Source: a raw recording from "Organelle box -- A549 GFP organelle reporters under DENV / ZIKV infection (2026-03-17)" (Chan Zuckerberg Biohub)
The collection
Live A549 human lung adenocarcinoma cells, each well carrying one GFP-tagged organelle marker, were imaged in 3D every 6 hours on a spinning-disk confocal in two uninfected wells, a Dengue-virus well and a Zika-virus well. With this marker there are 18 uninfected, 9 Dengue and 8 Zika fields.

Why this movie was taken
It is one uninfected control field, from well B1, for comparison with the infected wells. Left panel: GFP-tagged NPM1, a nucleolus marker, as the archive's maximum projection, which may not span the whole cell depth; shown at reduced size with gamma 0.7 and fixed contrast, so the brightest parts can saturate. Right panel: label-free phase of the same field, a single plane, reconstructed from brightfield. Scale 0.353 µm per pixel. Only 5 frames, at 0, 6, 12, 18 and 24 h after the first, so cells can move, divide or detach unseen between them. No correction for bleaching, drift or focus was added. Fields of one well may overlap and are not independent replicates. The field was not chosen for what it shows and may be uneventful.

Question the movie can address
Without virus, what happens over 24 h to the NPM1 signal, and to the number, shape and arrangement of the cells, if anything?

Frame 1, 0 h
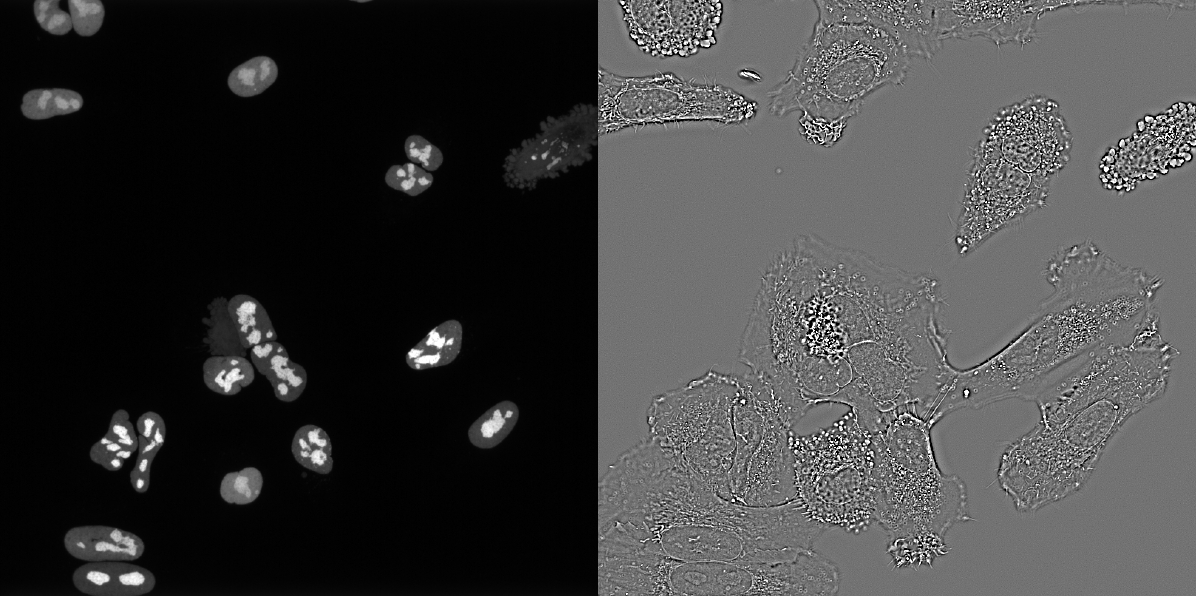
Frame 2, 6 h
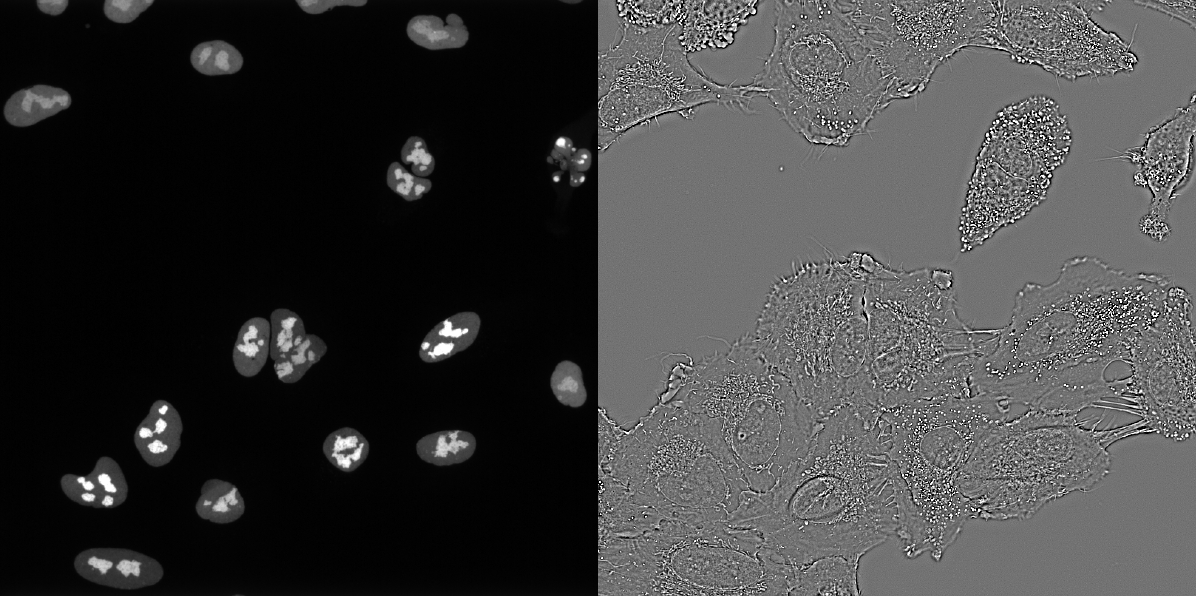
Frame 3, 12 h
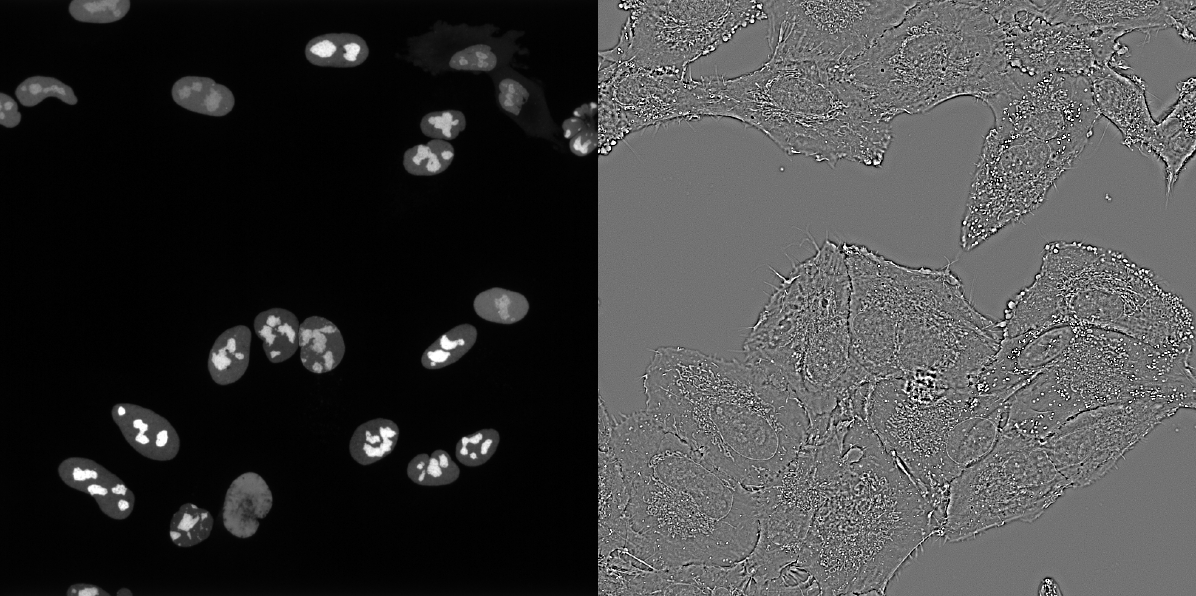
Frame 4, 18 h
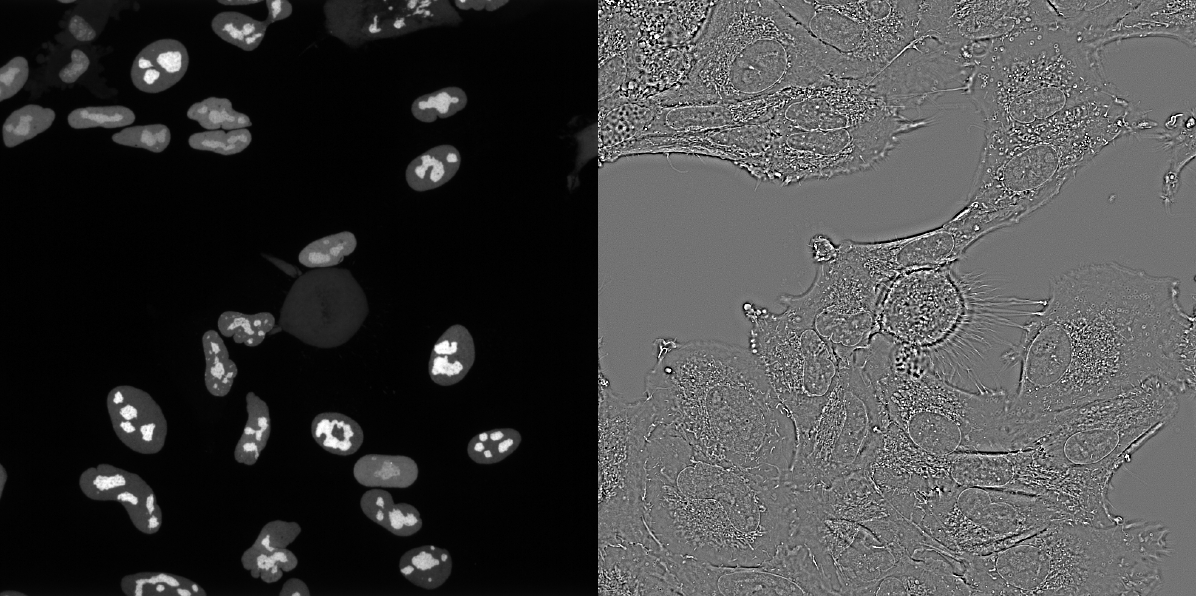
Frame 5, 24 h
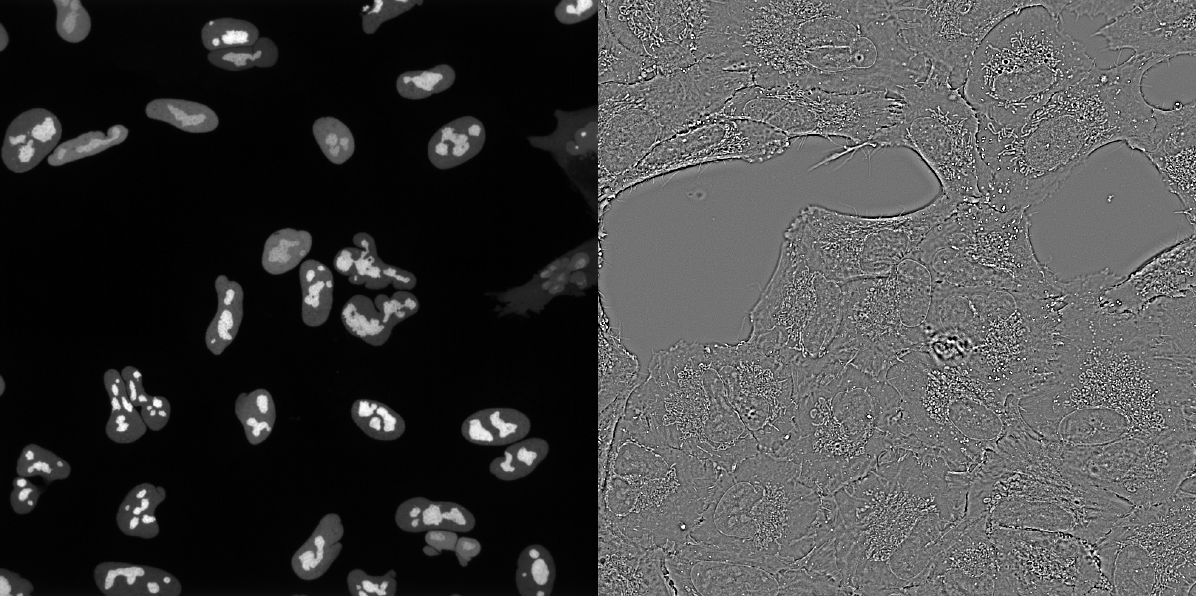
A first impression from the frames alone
One lineage may show a whole cycle: lobed sisters, smooth interphase, then lobed sisters again. Seen: the crumpled pair of 0 h is succeeded at 6, 12 and 18 h by two neighbouring nuclei in nearly the same place, which become larger and smoother. At 24 h the upper one is replaced by two pressed-together lobed nuclei, and the lower position holds a strongly constricted or paired nucleus. Inference: if these are the same cells, one sister completed a cycle in roughly a day, and deep lobing recurred after the next division. Lobing would then be a recurring early-G1 stage in this lineage, erased during nuclear growth, rather than permanent damage. The constricted lower nucleus hints that the other sister divided at a similar time. The notes compared the two pairs but did not treat them as one lineage.

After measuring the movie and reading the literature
Two sister nuclei probably divide within a day
In one uninfected lung cancer cell family, two misshapen sister nuclei seem to grow for 18 hours and then divide into misshapen daughters again, but only one of the two became smooth in between, and other cells do not show that growth removes the misshaping.

What speaks against the claim comes first. The test it most needs, watching these cells pass through mitosis, cannot be done at 6 h spacing. A test that could be run, whether growth removes lobing, did not support it: of 19 irregular nuclei followed for one interval in four uninfected fields, 2 of 9 that grew became smooth, against 3 of 10 that did not. Within the family itself, 1 of 2 sisters went from lobed to smooth to lobed; the other was bent at its largest.

The family is nevertheless probable. At 0 h two pressed, irregular nuclei are separated by a cell border in phase, as sister cells could be. From 6 to 18 h two nuclei hold the site, moving 1-27 px per step while alternative pairings need 67-80 px. They grow in parallel, from 207-221 to 375-377 µm², with similar GFP-NPM1 totals. At 24 h the upper is replaced by two nuclei, and near the lower are a notched nucleus and, 40 µm from that, two apposed bodies. Summed signals are 1.14 and 1.13 times the mothers', but about a third of random pairs of nuclei would pass that check, so it identifies nothing by itself. Two sister divisions remain the best explanation (inference, about 70%); the distant lower products are its weakest link.

Seen: the upper nucleus becomes smooth, solidity 0.92 to 0.98, and the nuclei that follow are again lobed, about 0.83-0.86, a rough value because they touch. The lower goes from 0.82 to 0.93 and back to 0.87 at 18 h. Projection could alter these values, though it is unlikely to create all of the shapes. Untested: cause, cycle phase and damage. Granular cytoplasm lies in the lower nucleus's hollow, so indentation is a live alternative.

Elsewhere, 0 of 3 other uninfected movies show the full sequence. One has lobed nuclei six hours after a filmed telophase, with ambiguous identities. A second pair in the main movie rounds over 18 h but dips first. Objects of 100-150 µm² fall below solidity 0.93 in 34% of cases, against 22-26% in larger classes: a slight trend, no clear stage. Three of 44 smooth linked nuclei became lobed without evident division.

The record has no paper. Nearest opened work, PMC13761373, already times nuclear blebs to the hours after mitosis and finds about half reabsorbed; PMC10308086 and PMC8730821 explain folded-to-smooth nuclei by spreading. What remains new is one A549 family with irregular nuclei at both ends. It does not show that lobing is a recurring early-G1 stage.

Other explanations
1. Shape varies with spreading, crowding or migration, whatever the cycle stage (about 45% as main cause). For: 22-26% of objects in each size class above 150 µm² are below 0.93; area-solidity rho is 0.23 over 353 objects, 0.12 (p=0.054) above 150 µm², and not significant in the main field; 3 of 44 smooth nuclei became lobed within 6 h with no drop in signal that would suggest division. Regression to the mean would explain 16 of 19 irregular nuclei rising. Against: the upper nucleus smooths steadily over 18 h.
2. Indentation by juxtanuclear organelles or centrosome (about 30% as contributor, not exclusive). For: in phase, granular cytoplasm lies in the concavity of the lower nucleus at 18 h and of lower products at 24 h. Against: no marker.
3. Different cells moved into the site (about 15%). For: 6 h gaps; signal budget not specific. Against: linking from 6 to 18 h.
4. Only the upper sister divided, the left products being from another cell (about 15%). For: 91 px. Against: the nucleus at 140,511 has about half the 18 h lower signal (433 of 800), though 24 h nuclei in this field typically have about 466.
5. Segregation error or fragmentation at division in the left lower cell (about 20%). For: two bodies with a weak link. Against: projection, no DNA label.
6. Projection or segmentation as the whole explanation (about 5%); they do affect exact solidities, the 24 h upper split most.

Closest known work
Nearest opened: PMC13761373 (in part): NLS-GFP time-lapse of mouse fibroblasts; nuclear blebs typically form within 12 h after mitosis, about half are reabsorbed in interphase and half reach the next mitosis. Same: deformity timed against mitosis, partly reversible. Differs: small blebs rather than whole-nucleus lobing, other cells, no mother-to-daughter recurrence in the passages read. Left as new: one unfilmed-mitosis A549 family with irregular daughters at both ends.
PMC10308086 (in part) and PMC8730821 (in part): folded nuclei with excess lamina become smooth as cells spread; the first says nuclei are rounded just after mitosis, partly contrary to the reading here. Differs: spreading, not growth across a cycle.
PMC12669695 (in part): in HeLa, Aurora A loss gives misshapen nuclei at mitotic exit, with circularity and solidity measured. Differs: perturbed cells.
PMC4350100 (abstract only): YB-1 knockdown gives lobulated nuclei at reassembly. PMC10338514 (abstract only): inward nuclear fluctuations rise in late G2 and prophase.
None found following one A549 lineage through lobed, smooth and lobed states.

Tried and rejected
Phase registration for drift: implausible after 12 h, not used. Signal budget as proof of identity: rejected, 32-35% of random pairs pass. Growth as eraser of lobing: not supported, 2 of 9 against 3 of 10; over all 80 links solidity rose in 32 of 43 that grew and 17 of 37 that did not, but median changes were only +0.0045 and -0.0013. Link limits: repeated frames of the same cells, automatic splits, some links may be wrong; one starting object is a torn or rounded cell, not a normal nucleus. Area versus solidity as cycle surrogate: weak, p values optimistic since cells repeat. Filmed mitosis in uninfected2_1: very lobed or multi-part nuclei at 12 h, then one at 0.972 and one object at 0.852 at 24 h, identities ambiguous; a neighbour without filmed mitosis goes 0.952, 0.926, about 0.865, identity uncertain. Early-G1 pair in uninfected1_4: candidates later at about 0.97 and 0.91, links ambiguous; seeds failed on the 12 h cells. A second main-movie pair rounds while growing but first falls from about 0.95 to 0.92-0.93.

